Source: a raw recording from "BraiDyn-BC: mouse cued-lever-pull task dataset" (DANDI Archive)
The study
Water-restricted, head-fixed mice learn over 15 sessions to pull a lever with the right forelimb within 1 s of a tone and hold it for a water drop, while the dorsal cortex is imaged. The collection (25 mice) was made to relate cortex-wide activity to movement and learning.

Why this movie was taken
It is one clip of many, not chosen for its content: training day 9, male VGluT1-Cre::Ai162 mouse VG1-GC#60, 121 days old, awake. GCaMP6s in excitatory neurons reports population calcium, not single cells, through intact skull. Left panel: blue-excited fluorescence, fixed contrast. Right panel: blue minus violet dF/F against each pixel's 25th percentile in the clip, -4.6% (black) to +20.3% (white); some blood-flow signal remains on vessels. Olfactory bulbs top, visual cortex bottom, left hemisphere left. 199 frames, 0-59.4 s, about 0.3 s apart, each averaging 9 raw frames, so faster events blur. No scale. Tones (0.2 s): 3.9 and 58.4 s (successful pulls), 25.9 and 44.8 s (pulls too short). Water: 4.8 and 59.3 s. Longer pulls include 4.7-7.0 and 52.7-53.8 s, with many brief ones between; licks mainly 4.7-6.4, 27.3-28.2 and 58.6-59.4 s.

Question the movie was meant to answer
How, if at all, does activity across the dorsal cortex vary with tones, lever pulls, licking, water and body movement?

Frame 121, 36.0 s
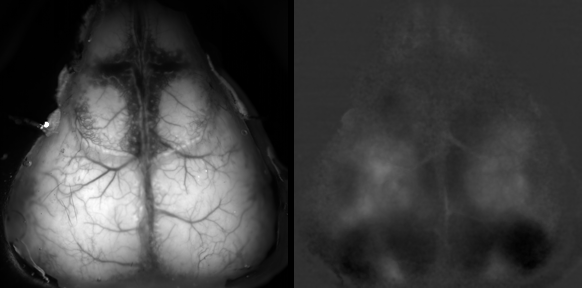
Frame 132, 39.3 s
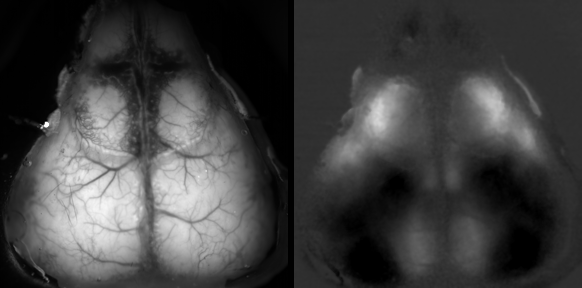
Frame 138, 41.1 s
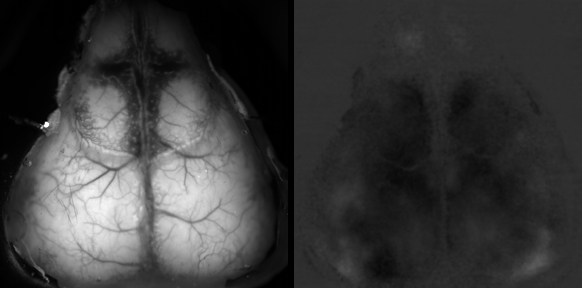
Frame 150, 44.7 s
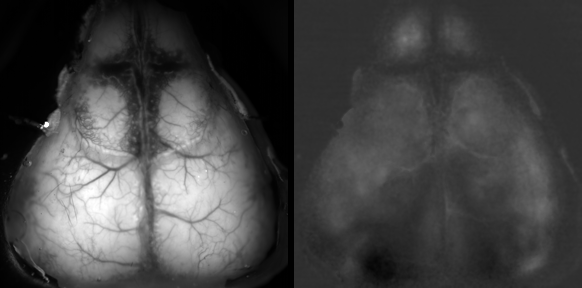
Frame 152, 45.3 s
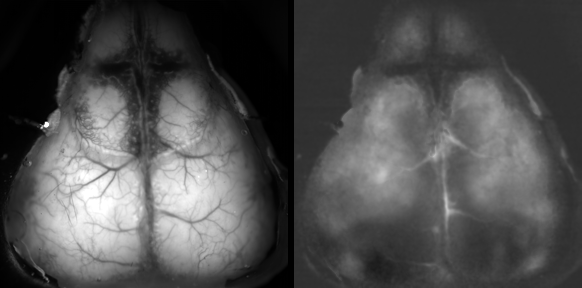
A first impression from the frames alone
Strong frontal burst with deep limb-cortex silence in a nearly still, uncued mouse. The frames show both lateral frontal fields and the adjoining lateral, probably mouth, cortex strongly active at 39.0-39.3 s. Limb/trunk somatosensory cortex and then core visual cortex fall well below baseline, with sharp borders. No pull, lick, tone or water is recorded, and the notes put body load near its lowest. Weaker versions occur at 24.9-25.2 s and 42.3-43.5 s, so the layout recurs. The notes report that the uncorrected fluorescence dips too, and bridging veins have little contrast here, so a pure blood artefact is unlikely. Inference: this could be active withholding, a face or jaw movement that misses the spout, or a quiet-state network in which frontal output and limb input alternate.

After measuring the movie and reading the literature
Face-area cortex fires while limb cortex stays quiet
While a mouse sat still with no cue, lever pull or recorded lick, cortex at the front and sides of both hemispheres, probably serving the face and mouth, was strongly active for about a second while the limb area was near its lowest level; an unrecorded face or mouth movement is a likely but untested cause.

What cannot be tested comes first. No face or jaw trace, raw violet movie or silencing experiment is available, so the cause is inferred.

What is seen is solid. Around 39 s lateral frontal cortex on both sides, with adjoining and probably mouth-related cortex, rises to 13.5% and returns in about two seconds, while limb somatosensory cortex falls to the display floor. There is no image motion and the background hardly varies. Blue fluorescence alone shows frontal +11.5% and limb -3.6%. Correction adds about two points to the later limb dip, and clipping hides its true depth. "Silence" is relative to the 25th percentile of a clip in which limb cortex is often active. Averaging to 0.3 s cannot make so long an event, but blurs its order.

Limb signal falls first, frontal cortex rises, then lateral visual cortex dips while medial posterior cortex brightens.

How often do the two halves meet? With one rule for still periods, limb cortex was in its lowest fifth at 3 of 3 frontal peaks in mouse #60 (two in this clip, one on day 10; none qualified on day 6), and was falling in all three. In the other three mice the count was 3 of 20, and overall 6 of 23, where chance gives about 4.6. So the combination is repeatable in this mouse on very few events and does not generalise.

Two findings favour coincidence with stillness. Limb signal follows body load in 6 of 6 clips, and 64 of 102 still, limb-low frames have no frontal activity. Removing this event abolishes the main clip's negative quiet-frame correlation. Against this, the day-10 clip keeps a negative still-frame correlation (-0.33), and limb was falling into every mouse #60 peak.

All three mouse #60 events were followed by a pull within 0.8-1.4 s, which keeps preparation or withholding open. Yet this layout precedes only 5 of 41 pull or lick onsets in that mouse, and tones follow enforced no-pull intervals.

I favour an unrecorded orofacial act, or its preparation, in a still body, at about 52%; true alternation about 22%, pull-related preparation or withholding about 20%.

The passages of the source paper read do not report such events. The nearest work opened, PMC7332290, ties tongue and whisker movement to facial and lateral frontal cortex. What remains new is one uncued example with limb cortex at its low, plus two smaller copies in the same mouse. Aligning such events to the tracked jaw, nose and whiskers would decide.

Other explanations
Quiet-state alternation with true limb suppression, about 22%. For: 3 of 3 peaks in mouse #60 as above; ordered sequence with visual dip and medial posterior rise in the main event. Against: 3 of 20 in other mice; frontal and limb correlate positively over every whole clip (0.28-0.87); without this event the main clip's quiet-frame r goes from -0.27 to +0.10.
Preparation or withholding of a pull, about 20%. For: pulling between trials extends the wait; all 3 mouse #60 events are followed by a pull within 0.8-1.4 s (40.1 and 26.1 s; 4.1 s on day 10), two of these after a tone that came about 1 s after the event. Against: the layout (frontal >2.5% with limb <0, 0.3-1.8 s earlier) precedes only 2 of 17 pull/lick onsets in the main clip, 2 of 11 on day 6 and 1 of 13 on day 10. Tones come only after a no-pull interval, so stillness before a tone is built into the task. No withheld-pull measure exists here.
Blood-flow or correction artefact as the whole, about 4%: blue alone shows both halves, but correction adds about 2 points to the late limb dip. The violet frames themselves were not available; violet is only blue minus corrected.
Motion, noise or aberrant discharge, about 2%: shift <=0.04 px; event lasts about 2 s; authors report no aberrant short large events.
Effect of processing: averaging 9 raw frames (0.3 s) cannot create an event lasting about 7 output frames, but blurs lead and lag to about 0.3 s. The per-pixel 25th-percentile baseline makes 'below baseline' depend on this clip. The 60-s excerpt limits the number of events and cuts off what preceded the day-10 one. No projection was made; widefield pixels sum over depth and scatter.

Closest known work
Nearest: PMC7332290 (opened, passages). Mesoscale GCaMP in mice trained to withhold licks; video-to-brain correlation maps tie tongue, whisker and hindlimb movement to limb and facial cortices extending into frontal motor areas, with large ALM signals in lick bouts. Same: method, ALM/orofacial field, withholding task. Left as new: an uncued burst without a recorded lick, with limb cortex at its low.
PMC8285666 (opened, passages): delayed licking; transient suppression of tongue-jaw cortex, then activity spreading through ALM/tjM1 and limb/trunk, largely explained by preparatory movement. Differs: cue-triggered, and the suppressed area is orofacial.
PMC10645427 (opened, passages): facial-nerve activity linked to parietal/retrosplenial/M2 cortex; a more medial network.
PMC11136495 (opened, passages): twitch, whisk and walk behaviours with distinct ensembles; two-photon, not this layout.
PMC12136752 (only abstract text available): rostral forelimb-orofacial area for mouth-hand actions; a location lead.
Vanni et al. 2017 and Mohajerani et al. 2013 (cycling between cortical modules) were seen only as references, not opened; they may well contain this pattern.

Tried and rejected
Motion, repeated frames, background noise: rejected. Pure haemodynamics: rejected for the pattern, accepted as part of the limb-dip depth.
General negative frontal-limb relation at rest: still-frame r was -0.25 (main), +0.32 (day 6), -0.33 (day 10), +0.10, +0.13, +0.58. Mean limb signal with frontal >2.5% versus <1% was lower in the main (-1.46 vs -0.12) and day-10 (-3.24 vs -0.18) clips and higher in the other four, but with only 9, 4, 3 and 5 high frames in four of the six clips.
The 42-43 s episode as a second event: rejected.
My earlier statement that other pulls in the clip have no such prelude was wrong: the 26.1 s pull has one, giving 2 of 17.
Limits: ROIs in other mice placed by eye; load known in 2-s bins; floor clipping; overlapping frames in resampling; three events in mouse #60.

